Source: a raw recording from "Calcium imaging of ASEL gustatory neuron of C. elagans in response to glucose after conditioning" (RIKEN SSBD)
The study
Adult C. elegans were fed overnight on NaCl-free plates with 100 mM glucose (conditioned) or without (naive), then held in a microfluidic device while glucose at the nose was stepped down and back up. The taste neuron ASEL carries the FRET calcium indicator YC2.60; the YFP/CFP ratio rises with calcium.

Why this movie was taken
It is one of many recordings comparing naive wild type, conditioned wild type and conditioned unc-13(e51), a mutant defective in synaptic transmission. This worm is conditioned unc-13(e51). Same field in three panels: CFP (left), YFP (middle), ratio (right; blue 2.3 or less, red 4.6 or more, brightness following total fluorescence). 0.4 µm per pixel; 241 frames, about 0.55 s apart, 0 to about 132 s. Glucose starts at 15 mM, drops to 0 at about frame 101 (55 s) and returns to 15 mM at about frame 201 (110 s); switch frames are inferred from the protocol. Background-subtracted and smoothed, with no motion, bleaching or bleed-through correction. Colour at dim edges or in autofluorescent tissue is not a calcium readout; movement and focus also change brightness.

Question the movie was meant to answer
Does calcium in ASEL change when glucose is removed or returned in a conditioned worm with defective synaptic transmission, and if so, when and in which direction?

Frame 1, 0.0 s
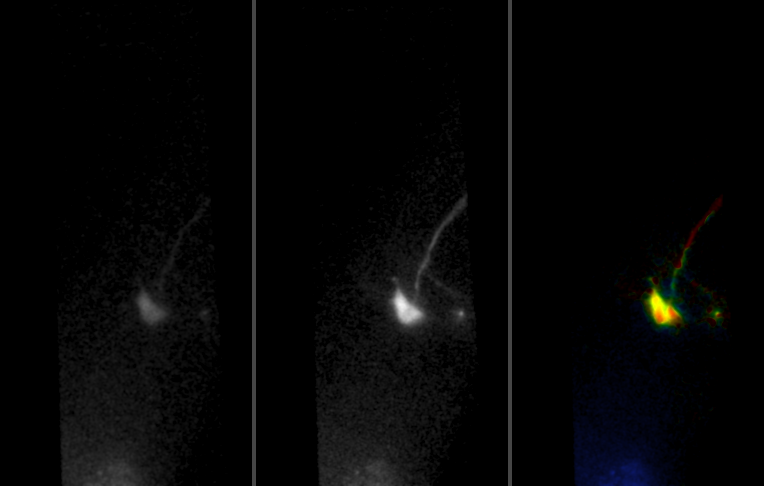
The system is ASEL, the left ASE taste neuron, in the head of a living worm. Its cell body sends a dendrite to the nose, where a cilium meets the fluid, and an axon into the nerve ring, where it signals to interneurons. From other work, ASEL is best known as an ON cell for NaCl: salt increases engage receptor guanylyl cyclases, cGMP opens TAX-2/TAX-4 channels, and depolarisation admits calcium. Here the stimulus is glucose, after overnight feeding with glucose and no salt. UNC-13 primes synaptic vesicles for release, so a response surviving in unc-13(e51) would not need normal vesicle-mediated input from other neurons. It could arise within ASEL, though neuropeptides and gap junctions might still contribute.

ASEL is now in 15 mM glucose, 55 s before removal. Its soma expresses YC2.60 strongly and its ratio lies in the middle to upper part of the scale, so the indicator is well off its floor and calcium could register a change either way. One frame cannot show whether this level is steady. The dendrite leads toward the nose; the fainter side process and bright spot are probably axon, but too dim for trustworthy ratios. The low-ratio tissue farther back is probably autofluorescent.

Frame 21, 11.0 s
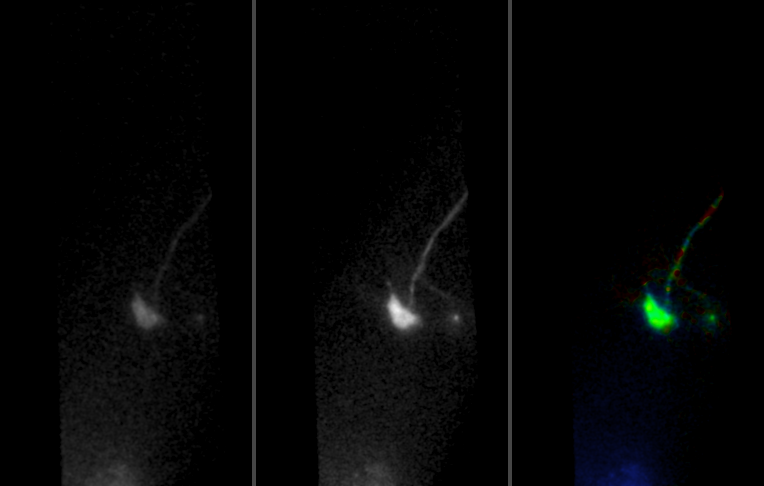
ASEL's calcium probably falls early in this interval, although glucose is still 15 mM, so this is not a response to removal. The soma's YFP/CFP ratio drops from about 4.1 to 3.2 within roughly 4.5 s, from the upper part of the scale to just below the middle. It then stays low with small fluctuations and steps up to about 3.4 by 11 s. The soma barely moves during the drop, so displacement is a poor explanation.

The starting level was therefore not a steady baseline. ASEL may have been recovering from a transient that began before recording, spontaneous or triggered by handling or by the excitation light coming on. Calcium would then be cleared by pumps and exchangers, with high-affinity YC2.60 releasing it slowly and stretching the apparent decay.

YFP bleaching is unlikely to be the main cause, because YFP dims only a few percent while CFP brightens by about a quarter. Illumination alone should also act in every worm, yet in other recordings of this set the ratio starts flat in one unc-13 worm and soon rises in a naive wild type. Some light-induced change in CFP remains possible. The later plateau is the better reference for the glucose step.

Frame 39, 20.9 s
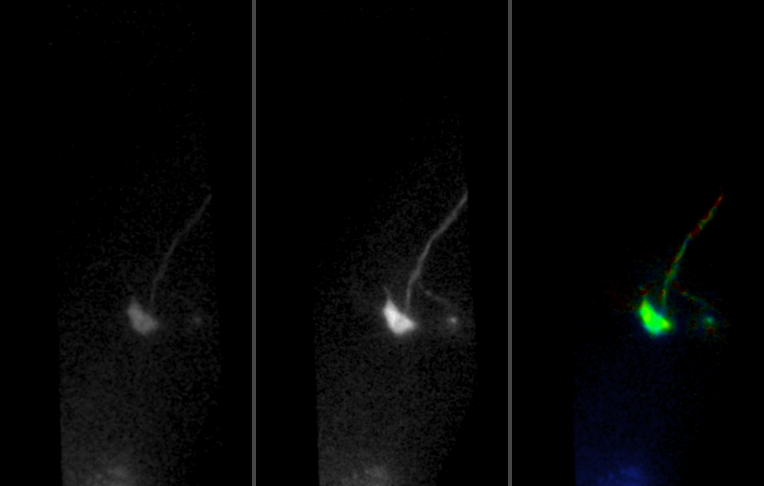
ASEL shows no lasting calcium change while glucose stays at 15 mM. Its soma ratio drifts slightly above the middle of the scale at about 16 to 19 s, but is back near its 11 s level by 20.9 s. The drift spans several seconds, so it could be a weak spontaneous calcium fluctuation, with small changes in channel opening briefly outpacing extrusion. It is too small to call a response, and the soma shifts slightly as the ratio comes back down, so movement or focus may contribute.

Progressive YFP bleaching alone would not produce this upward drift, although it could still have contributed to the first drop. The dendrite and presumed axon flicker too much to show whether any signal spreads from the cilium. The working baseline is therefore a mid-scale ratio with slow wander, and a glucose-removal response should exceed that wander and follow the switch.

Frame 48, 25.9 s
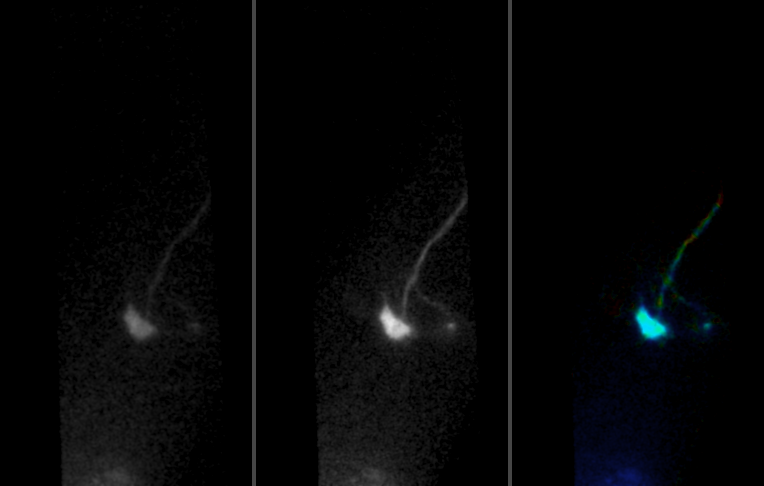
ASEL's calcium probably falls again, about 30 s before glucose is removed, so this too is spontaneous or still part of settling after the start. The soma ratio leaves mid-scale at about 22 s, drops most by about 24 s, then edges down to the lower-middle of the scale. The presumed axon spot and the dendrite near the soma also tend lower, though both are dim.

Calcium channels in ASEL have probably closed somewhat, perhaps as the cell repolarised, letting pumps and exchangers outpace entry. Resting entry must then have been holding the earlier level up. With vesicle release impaired by unc-13, this may be intrinsic to ASEL, but one recording cannot show that. Most of the fall precedes the soma's small shift, and a fairly quick drop after a plateau fits steady bleaching poorly, although focus remains possible.

The mid-scale level I took as the baseline was therefore not settled, and a removal response must stand out from swings this large.

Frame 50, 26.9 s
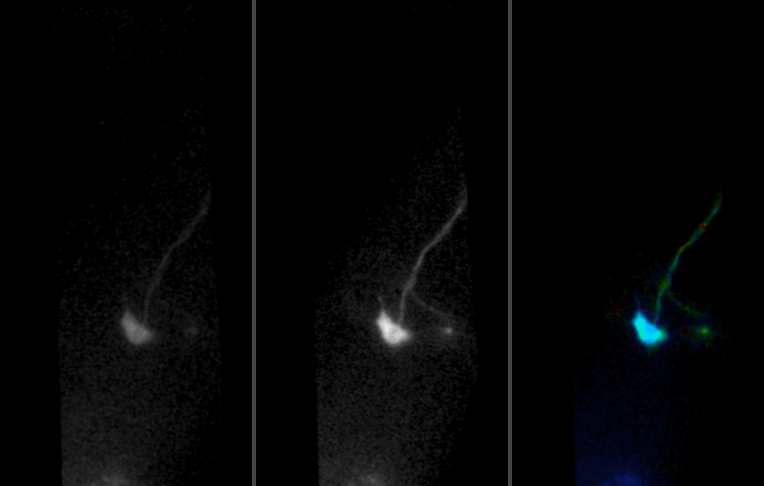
ASEL's calcium shows no clear new change over this second, while glucose is still 15 mM. The soma ratio stays in the lower-middle of the scale: it is marginally higher at 26.4 s, then marginally lower at 26.9 s, no more than frame-to-frame flicker. Calcium entry and extrusion are probably close to balance at the lower level reached after the recent fall, though one second cannot establish a new baseline.

The worm's head tissue does move: the soma and presumed axon spot shift slightly backward while the far visible part of the dendrite barely moves. Small muscle contractions in the held worm, or passive shifting, could do this. The soma's ratio also becomes patchier, with a lower centre and higher margin, which fits motion or focus better than a local calcium gradient. The axon spot's ratio rises as the soma's falls slightly, but the spot is too dim to show separate axonal calcium entry.

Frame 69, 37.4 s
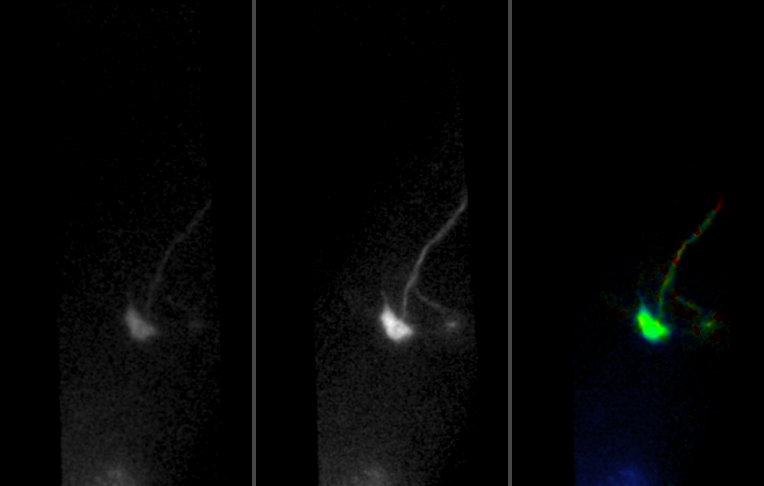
ASEL's calcium probably rises again, about 18 s before glucose is removed, so this is spontaneous activity rather than a response to removal. The soma ratio first wavers in the lower part of the scale, with a small bump near 32 s that is gone by 34 s. It then climbs by 36 s and reaches about mid-scale by 37.4 s. CFP dims in the soma while YFP stays bright, the opposing shift expected of more FRET, and the tissue farther back keeps its low ratio. The soma moves slightly forward, so focus may contribute, but the rise across the whole soma fits calcium entry better.

A modest depolarisation has probably opened voltage-gated calcium channels, so that entry outpaces extrusion. In unc-13 this may be intrinsic to ASEL, though gap junctions or neuropeptides remain possible. The recovery also shows that the fall at 22 to 24 s was reversible, not bleaching: ASEL seems to fluctuate between levels before the stimulus.

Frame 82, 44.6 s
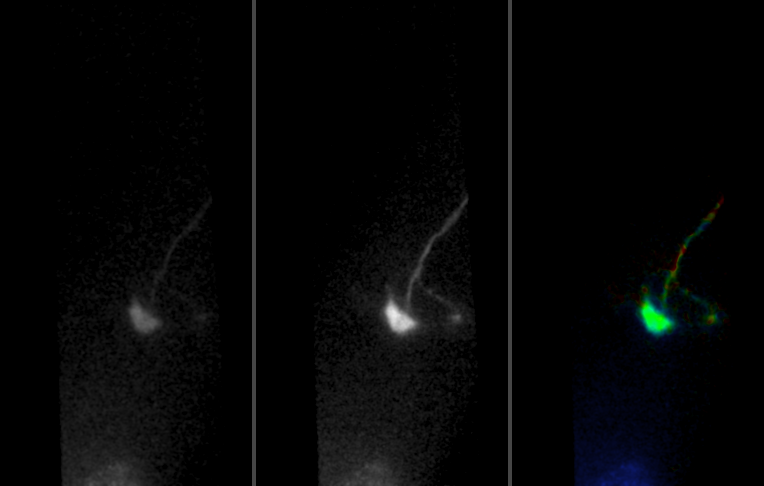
ASEL completes a small spontaneous calcium transient, still about 10 s before glucose is removed. The rise under way at 37.4 s continues until the soma ratio peaks somewhat above mid-scale near 40.7 s. It then slips back to about mid-scale by 42 to 43.5 s and slightly below by 44.6 s. Calcium entry probably outpaced extrusion for a few seconds, then channels closed as the cell repolarised and pumps and exchangers caught up.

From the peak to 44 s CFP brightens slightly and YFP dims slightly, as expected of less FRET, though each changes by only about 2%. The soma drifts forward by under 2 µm around the peak and about 1 µm more by 44.6 s, when its rim reads lower, so focus may account for part of this small fall.

The dendrite and presumed axon remain too noisy to show where the transient began. Fluctuations lasting several seconds therefore persist despite impaired vesicle release, so a single small swing after the switch would be weak evidence of a glucose response.

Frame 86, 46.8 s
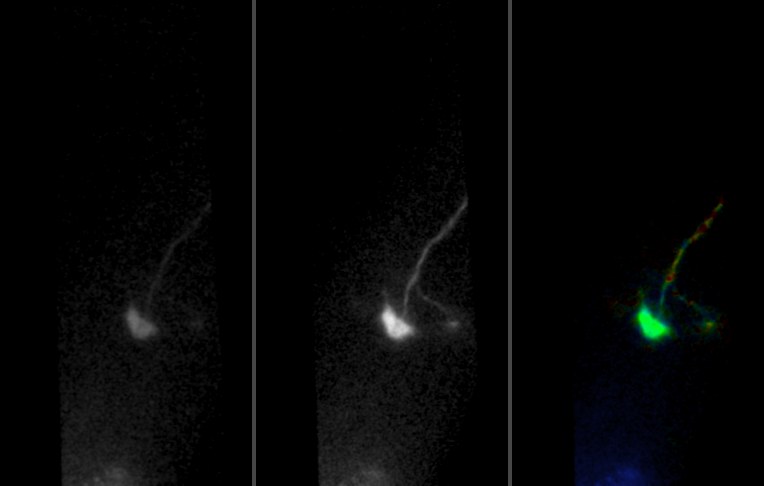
ASEL's calcium shows no lasting change over these two seconds, with glucose still at 15 mM and removal about 8 s away. The soma ratio rises at 45.1 s, most at its outer, noseward end away from the dendrite, but is falling back by 45.6 s and is near mid-scale at 46.8 s. A rise confined to about one frame is probably flicker or focus rather than a calcium transient, because high-affinity YC2.60 releases calcium slowly and should stretch out the decay of a real one. The small dip at 44.6 s likewise did not start a sustained fall, so ASEL has probably settled near mid-scale after its transient, with calcium entry and extrusion roughly balanced.

By 46.8 s the soma and presumed axon spot have shifted backward by about 2 to 3 µm while the far visible dendrite stays in place. The tissue between them was therefore probably stretched or bent slightly, through weak muscle activity or passive slippage in the device, rather than the head moving as a unit. The soma ratio barely changes with this shift, so a displacement this small need not imitate a calcium response.

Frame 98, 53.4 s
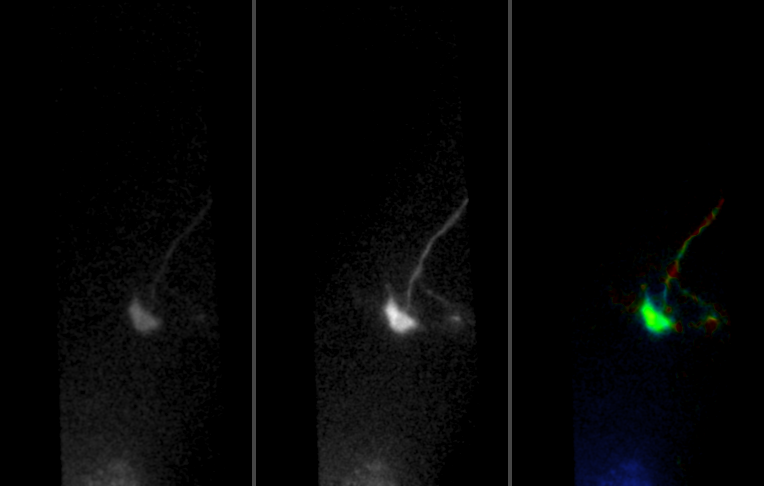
ASEL reaches the eve of glucose removal, less than 2 s away, with its calcium near mid-scale and almost steady. The soma ratio turns patchy at 47.9 s, edges up to about 3.5 near 49 s and then holds between about 3.45 and 3.55 through 53.4 s. Calcium entry may have increased very slightly, but the step is barely larger than flicker, and the patchiness just before it suggests that movement or focus contributed.

For the last 4 s, entry through partly open channels probably balances extrusion by pumps and exchangers. This makes a ratio near 3.5 the best local reference for the switch, with room for calcium to move either way. It is also higher than the pre-switch ratio of about 1.9 to 3.05 in five other worms of this set, so ASEL may be unusually active here even in 15 mM glucose, although expression and background could shift the absolute ratio. The earlier swings still warn that ASEL can leave this level without a stimulus. The soma and presumed axon spot end slightly farther forward, without a matching step in the soma ratio, so this small head movement does not imitate a response.

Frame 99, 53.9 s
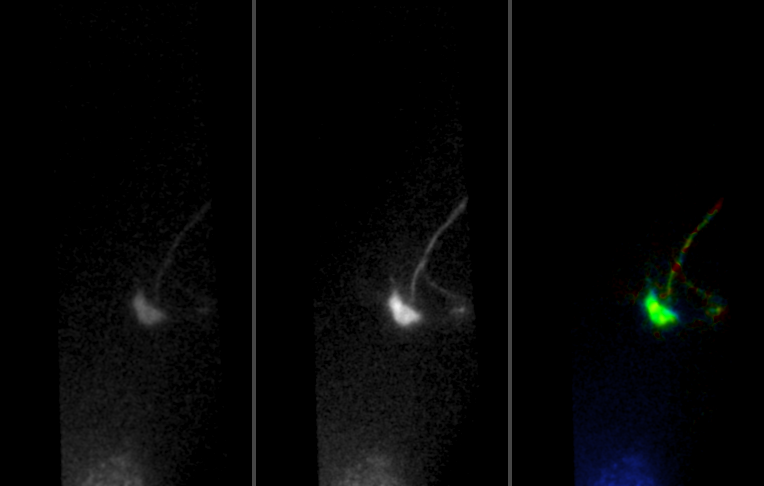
ASEL's calcium does not visibly change in this half second. Glucose is still 15 mM, with removal about 1 s away. The soma ratio stays near mid-scale, and its slightly higher patches are no more than frame-to-frame flicker, so calcium entry and extrusion probably remain close to balance.

The head tissue does move: the soma and presumed axon spot shift forward together, while the far visible part of the dendrite barely moves. The tissue between them has probably shortened or bent slightly, through a small head-muscle contraction or passive slippage in the device. Weakened transmission in unc-13 need not abolish all such movement.

Because this shift comes just before the switch, a brief ratio change in the next frames could reflect movement or focus. A glucose-removal response would be more convincing if it were sustained across the soma, with CFP and YFP moving in opposite directions.

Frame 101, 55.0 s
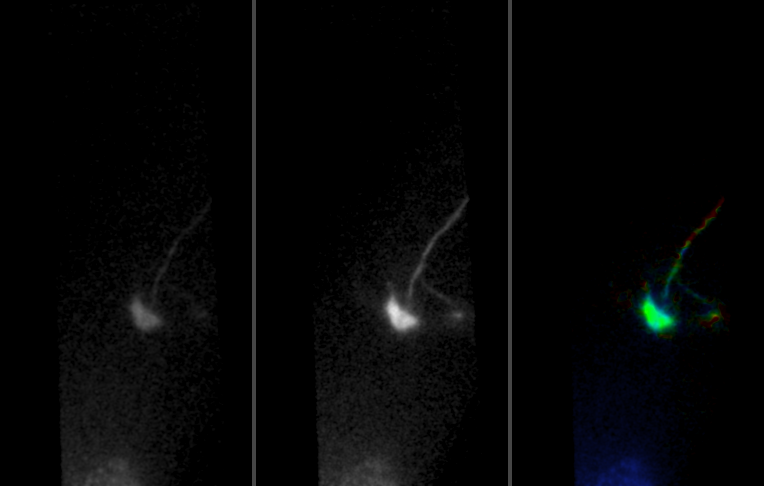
ASEL's calcium may be starting to dip just as the glucose switch is due, but this is not yet a removal response. The soma ratio slips from marginally above mid-scale at 53.9 s to about mid-scale at 54.4 s, then slightly below by 55.0 s. The first step precedes the nominal switch. Even if glucose began to fall at 55.0 s, fluid exchange at the nose, signalling from the cilium and slow calcium release by YC2.60 leave almost no time for a soma response.

A slight drop in calcium entry could explain the decline, as in earlier spontaneous swings. Movement competes with that reading: the soma and presumed axon spot shift backward by 55.0 s, reversing their recent forward displacement, and the lower ratio is strongest along the soma's dendrite-facing rim and in patches. The dendrite near the soma also reads lower, but it is dim. The coming seconds must show whether the fall deepens across the whole soma, or reverses.

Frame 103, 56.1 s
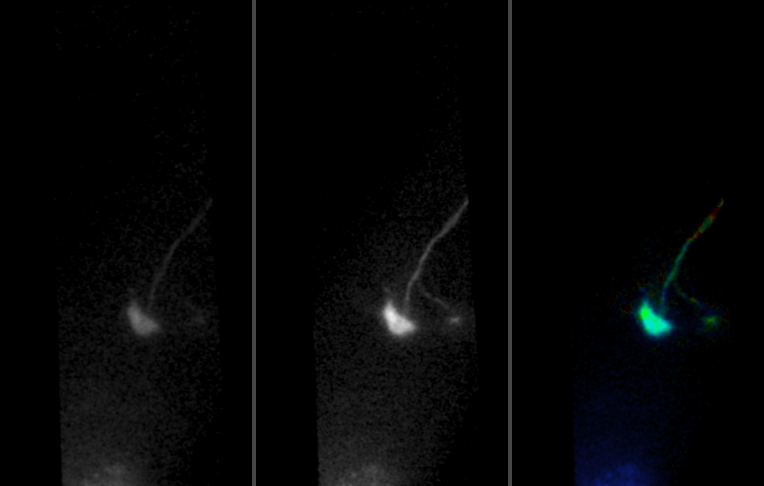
ASEL's calcium probably keeps falling in the first second after the nominal switch to 0 mM glucose, so no prompt removal response appears. The soma ratio turns patchier and lower at 55.5 s. By 56.1 s most of the soma is clearly below mid-scale, about 11% below its pre-switch level, with the end nearest the nose staying a little higher. In five other worms of this set, naive or conditioned wild type and three conditioned unc-13 mutants, the ratio is already 35 to 65% above its pre-switch level by this moment. ASEL can therefore answer removal within about 1 s, even with impaired vesicle release, and this cell does the opposite.

Fewer open calcium channels would let pumps and exchangers outpace entry. The decline began just before the switch and lies within the range of earlier spontaneous swings, so it is probably a swing rather than suppression by removal. The soma and presumed axon spot also shift backward, mostly after 55.5 s, so movement may explain some unevenness. Whether this worm's cilium was insensitive, already active, or not exposed to the full step cannot be told from the frames.

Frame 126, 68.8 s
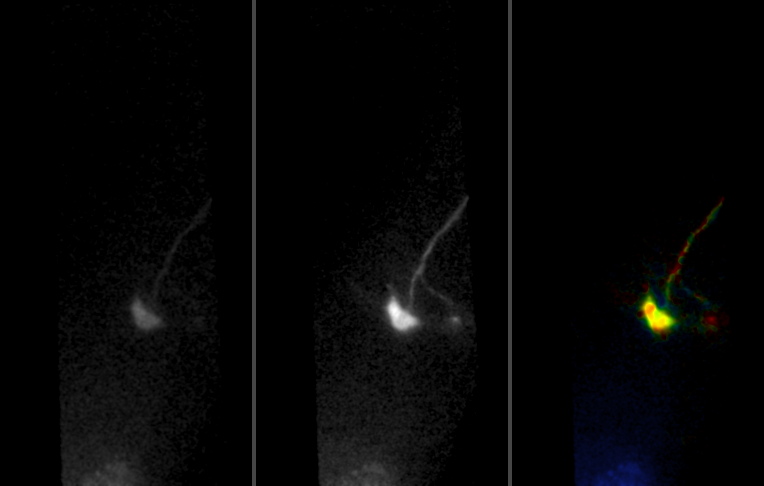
ASEL's calcium probably rises after glucose removal, but late and gradually. The soma ratio bottoms near 2.95 at 57 to 58 s, regains mid-scale by 60 s, pauses near 3.8 at 64 to 66 s and reaches about 4.1 by 68.8 s. CFP dims in the soma by nearly a fifth from the low while YFP brightens, as expected of more FRET, and the posterior tissue keeps its low ratio. The soma moves only slightly, so movement explains this poorly.

Calcium entry has probably outpaced extrusion for about 10 s. Removal as the trigger is doubtful. In five other worms of this set the rise starts within about 1 s, nears its peak within 2 to 7 s and gains 53 to 111% over the pre-switch level. Here it starts about 3 s late, peaks about 14 s after the switch and gains 17%. Measured from its low it is only about a third larger than the spontaneous rise from 35 to 41 s, and no steeper.

A weak, delayed response remains possible, for example if fluid exchanged slowly at this nose or the cilium was desensitised. A spontaneous transient that happened to follow the switch is at least as likely. Impaired vesicle release is not a sufficient explanation, since other unc-13 worms respond promptly.

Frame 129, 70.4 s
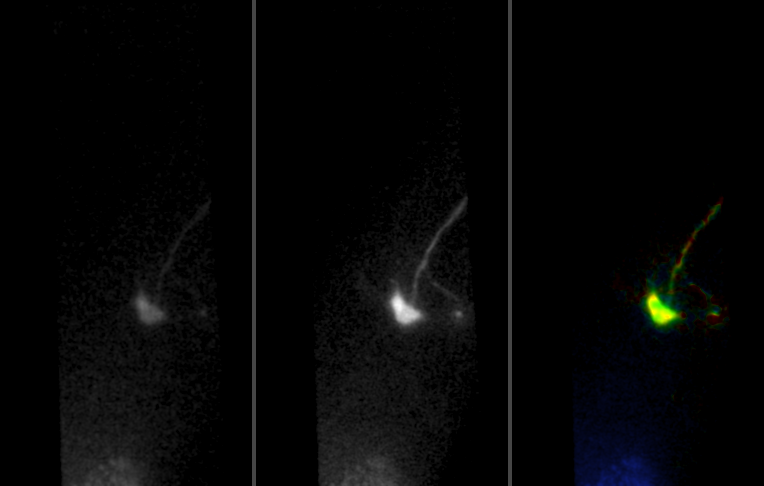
ASEL's calcium probably stops rising and begins to slip back about 14 to 15 s after the nominal glucose removal, with glucose still at 0 mM. The soma ratio is in the upper part of the scale at 68.8 s, a little lower and more even at 69.3 s, and moderately above mid-scale, near 3.9, by 70.4 s. Calcium channels may be closing as the cell repolarises or adapts, letting pumps and exchangers overtake entry, but under 2 s of decline cannot establish that the rise has ended.

Movement makes the size of the fall uncertain. The soma and presumed axon spot drift forward by about 3 µm, and at 69.8 s the soma splits into a high-ratio side and a lower dendrite-facing side. That split has eased by 70.4 s, so it fits motion or focus better than a calcium gradient. The ratio still exceeds its level before the switch, but this elevation came too late to be tied firmly to removal.

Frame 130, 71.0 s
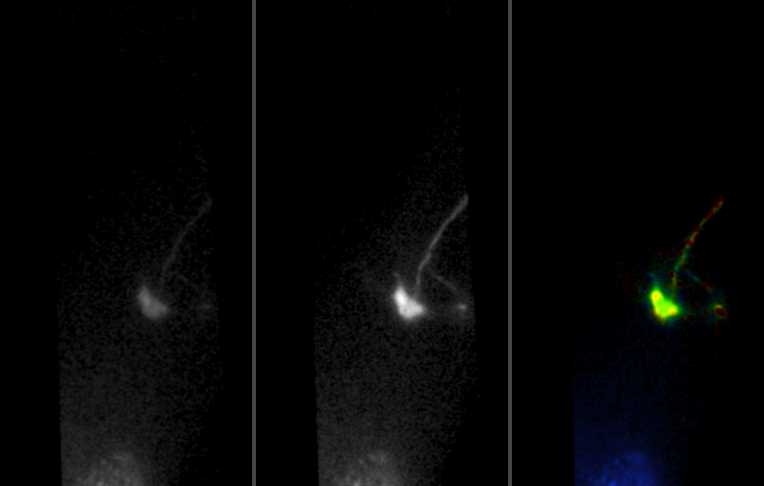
ASEL's calcium shows no clear further change over this half second, about 16 s after the nominal glucose removal. Most of the soma stays moderately above mid-scale. Its middle reads slightly lower than at 70.4 s while its two ends stay higher, but this is no more than frame-to-frame flicker. The decline from the peak has therefore neither reversed nor clearly continued. With glucose still at 0 mM, residual calcium entry may be partly offsetting extrusion, and slow calcium release from YC2.60 would also blunt any quick fall.

The head tissue moves again: the soma and presumed axon spot shift forward by more than 2 µm while the far visible dendrite barely moves, probably through a weak muscle contraction or passive slippage. The uneven soma ratio accompanies this shift, so motion or focus explains it better than local calcium differences. How long the late rise lasts remains open.

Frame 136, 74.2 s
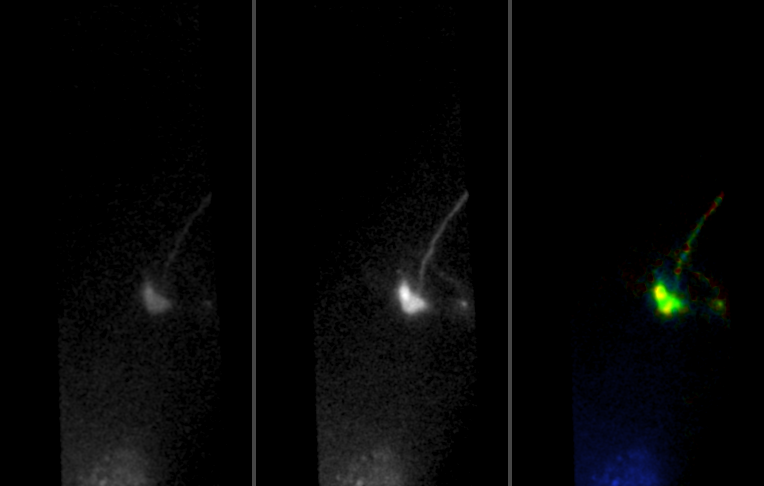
ASEL's calcium probably slips a little further and then levels off while still raised, about 16 to 19 s after the nominal removal. The soma ratio falls to about 3.7 by 71.5 to 72.0 s, then holds at 3.7 to 3.8 through 74.2 s. That is clearly below the 68.8 s peak, but still above the pre-switch level near 3.5: somewhat over half of the gain has gone. Glucose is still at 0 mM, so its return cannot explain the decline. Calcium channels have probably closed in part, through inactivation or repolarisation, so that pumps and exchangers now balance a smaller but still raised entry. A large spontaneous transient, or adaptation after a weak removal response, could look the same.

The soma and presumed axon spot drift slightly forward, mostly before 73.6 s. At 74.2 s the soma's outer side reads higher than its dendrite-facing side, which recalls the split seen during the earlier shift and again fits motion or focus better than a calcium gradient.

